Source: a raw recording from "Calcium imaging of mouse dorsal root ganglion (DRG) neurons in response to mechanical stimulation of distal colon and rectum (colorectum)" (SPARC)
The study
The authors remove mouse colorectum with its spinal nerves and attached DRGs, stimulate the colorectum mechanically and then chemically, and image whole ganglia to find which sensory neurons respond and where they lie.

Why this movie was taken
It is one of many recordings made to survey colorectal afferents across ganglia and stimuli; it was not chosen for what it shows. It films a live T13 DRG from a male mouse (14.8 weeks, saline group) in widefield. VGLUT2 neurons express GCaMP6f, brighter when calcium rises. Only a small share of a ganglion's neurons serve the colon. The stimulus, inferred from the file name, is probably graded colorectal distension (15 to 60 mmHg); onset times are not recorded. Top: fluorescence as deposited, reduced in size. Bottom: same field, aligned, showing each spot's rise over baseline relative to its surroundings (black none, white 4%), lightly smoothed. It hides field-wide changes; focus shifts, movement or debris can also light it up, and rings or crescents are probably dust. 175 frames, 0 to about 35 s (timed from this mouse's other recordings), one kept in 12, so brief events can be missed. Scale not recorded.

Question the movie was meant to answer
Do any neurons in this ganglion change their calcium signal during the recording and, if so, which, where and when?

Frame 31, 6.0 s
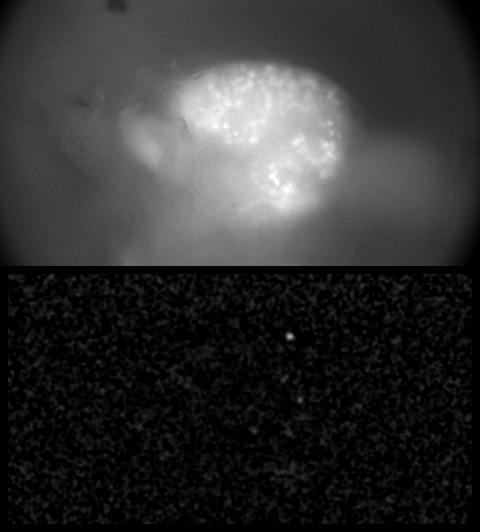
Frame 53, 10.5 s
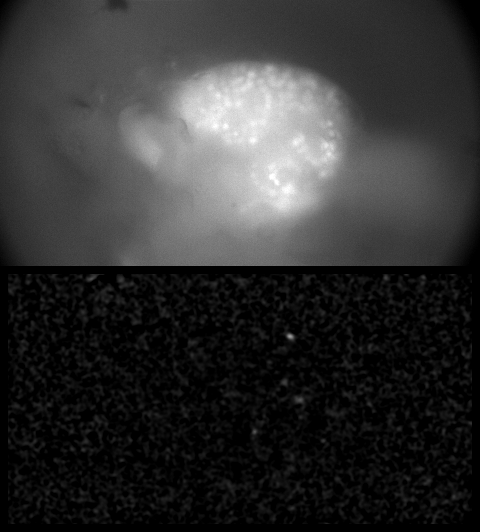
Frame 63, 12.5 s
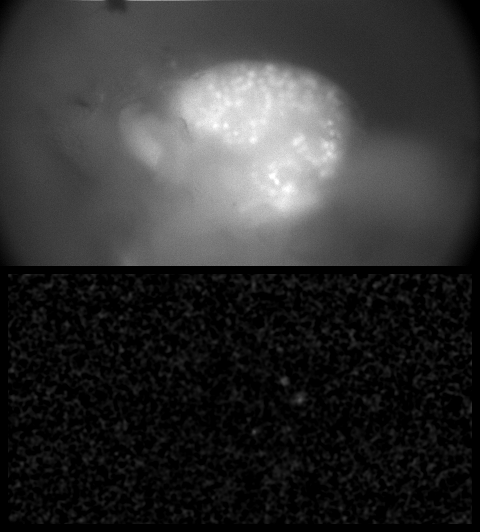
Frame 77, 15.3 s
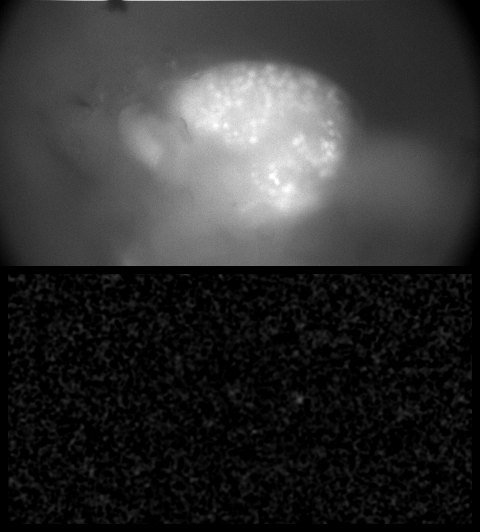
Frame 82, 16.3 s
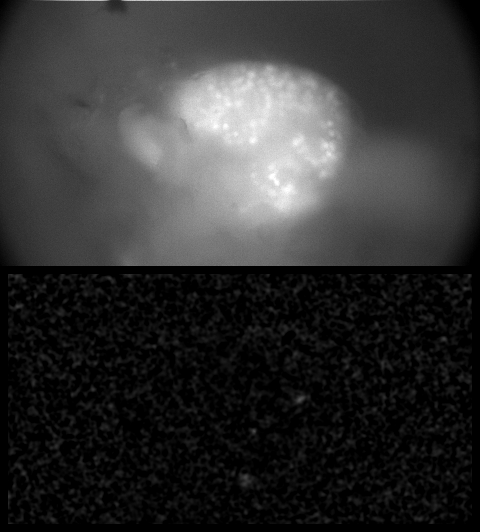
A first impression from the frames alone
One DRG soma alternates between brief small rises and long episodes that share the same ceiling. Seen: a small rise at about 2.6-4.6 s, a long episode at 5.8-13 s, silence of nearly 9 s, a second long episode at 21.8-32 s, and another small rise near 33.1 s, all in the same compact soma while its neighbours stay quiet. By the notes' measurement both long episodes reach about 7-7.5%, but the first sags after 2-3 s and the second holds level to 27 s. Established: a calcium plateau needs continued entry to match clearance. Inference: a shared ceiling with unequal duration could mean a fixed maximum firing rate, a limit on spike invasion of the soma at the axon's T-junction, or an intrinsic bursting state, rather than graded coding of pressure. The pattern fits no simple series of equal pressure steps, and the other recording of this ganglion (labelled mucosal shear) also shows this soma rising from about 23 s. That could reflect a shared protocol time or spontaneous bursting.

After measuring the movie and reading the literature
A sensory neuron's bursts ignore rising gut pressure
One nerve cell in a mouse sensory ganglion was active in two long and several short episodes that did not follow the order of four gut-pressure steps inferred from tiny tissue movements; it may have been firing on its own, but this was not tested, and its apparent shared upper limit is weak evidence.

Limits first. This is one soma (1 of 1), with two long episodes in one distension trial. No repeat distension trial of it, unstimulated recording, nerve block or spike record exists here, so cause and mechanism are untested.

A compact soma at the upper right rim of this T13 ganglion is genuinely active. In the unsmoothed deposited image it makes small rises at 0.2, 3.4 and 32.8 s (3-4%), a first episode at 5.7-13 s peaking at 9.5%, 8.5 s of silence, and a second from 21.7 to about 32 s with a level top near 8.7%. The highest excursion in 300 random ROIs was 3.1%, and no other place shares its trace. Could the processing have made it? Alignment and smoothing did not: the raw top panel shows it (r=0.9995 with the registered trace). Keeping one frame in 12 (0.2 s spacing) can hide brief detail and may alias the shear oscillation, but cannot create seconds-long episodes.

The 'shared ceiling' is weak. The processed panel clips at this cell. Brief raw peaks agree, but the 12-frame mean is about 1% higher in the second episode, and the shear recording reaches only 3.6-5.4%. A published single-spike transient exceeds 3.5%, so plain low-rate firing could give this level.

Tissue movement gives a candidate stimulus clock. In 2 of 2 distension movies from other mice the tissue moves in four growing 5-s windows, as expected from the published steps. The main movie shows 8 of 8 edges at sub-pixel size, though extra edges exist, an automatic fit was ambiguous and one shear-labelled movie has a faint similar pattern. Taking the windows as ascending steps (inferred), the neuron averages 4.9, 1.4, 0.2 and 8.1%. Three of six rises begin outside every window. Neither on/off (p=0.27) nor rank (p=0.12) predicts it, but one short trace has little power. Against my reading, windows 1 and 4 hold most of the signal and the 10.7 s bump coincides with window 2. Under shear the cell starts at 23.3 s and is strongest after the oscillating movement stops.

So the response is not simply graded with step order, as the first reader said; fixed-limit and T-junction ideas have no support here. Ongoing firing is most likely (about 55%); an unreliable or delayed colorectal response remains possible (about 30%).

The source paper's parts read mention no such episodes; its trace figures could not be inspected. Nearest known is PMC11017743, spontaneous DRG calcium activity in vivo. What remains is one modest further case.

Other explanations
1. Stimulus-driven but unreliable or delayed colorectal response (about 30%). For: episode 1 begins 1.6 s into window 1 and falls near its end, the bump coincides with window 2 onset, and the final plateau overlaps window 4. Against: near-zero signal in window 3, activity before window 1 and after window 4, late start under shear. It fits none of the paper's four classes by their stated rules.
2. True fixed ceiling from maximum rate or T-junction filtering (about 8% as the reason for similar peaks). For: similar 5-frame peaks, a level plateau. Against: only 2 episodes; longer-window means differ; the shear recording sits at 3.6% (23-30 s) and 5.4% (31-35 s); episode 1 sags immediately; the plateau is about twice the small events, and PMC7991386 reports over 3.5% for one spike, so low-rate steady firing could give such a level without a ceiling (inference). Spikes were not recorded.
3. GCaMP6f saturation: not excluded but unlikely. Another cell in the same mouse reaches 10.6% and PMC6513768 still saw larger signals at 8 Hz; yet cells differ in gain, and PMC11017743 states that GCaMP6 saturates near 0.5 Hz in DRG in vivo.
4. Intrinsic bursting: not excluded; no regularity can be judged from 2 episodes; a form of the best explanation.
5. Motion, focus, debris or display artefact (under 3%): argued against by compactness, repeated position, ring normalisation and sub-pixel motion. The 5.7 s onset is not at a movement edge; the 21.7 s onset lies 0.4 s before one, but no neighbour brightens with it.

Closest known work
Nearest: PMC11017743 (opened, passages): spontaneous calcium transients in single DRG neurons in vivo, silenced by nerve lidocaine; same kind of activity; differs in inflamed somatic L4, GCaMP6s, and in having the block that is missing here. What is left as new is only one further likely case, in an ex vivo T13 visceral preparation, set against stimulus windows recovered from tissue movement.
PMC7991386 (opened, partly read): same lab, preparation, indicator and stimuli; classifies neurons by evoked responses; no step-independent episodes in the parts read.
PMC6513768 (opened, passages): same approach in L5-S1 with intracellular recording; spikes resolved to 4 Hz, signal still elevated at 8 Hz; warns that transient size is not comparable between neurons; no T13 and no ongoing firing in the passages read.
PMC5106201 (opened, passages): GCaMP3 response against stimulation frequency in DRG neurons; says little can be learned about spike number or frequency.
PMC9847955 (opened, abstract and introduction passages): T-junction spike filtering in vivo; no calcium ceiling in those passages.
PMC4686302, PMC3081829, PMC6529466: abstracts seen in search only, not opened; C-fibre T-junction model, spontaneous activity in compressed DRG, spontaneous DRG activity after axotomy.

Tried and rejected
Bottom-panel plateau height: rejected because it clips at this soma. Applying the other mice's clock unchanged (5.6-30.1 s) to the main movie: replaced, since the main movie's own edges lie about 1.4 s earlier; against that unchanged clock the fit is also poor (r=0.22, shifted traces do as well in 20%). The automatic comb fit gave 3.8 s with a close rival (0.150 against 0.137); I used the directly measured edges, chosen by eye from the edge list. With a calcium kernel added the fits stay weak (on/off p=0.25, rank p=0.11). Matching the soma in lyr1 movies at the shifted position (45,274): traces at most 2-3%, not identifiable. Spike-rate deconvolution: depends on the assumed decay time, not used. Shared driver: no second cell with the same trace.

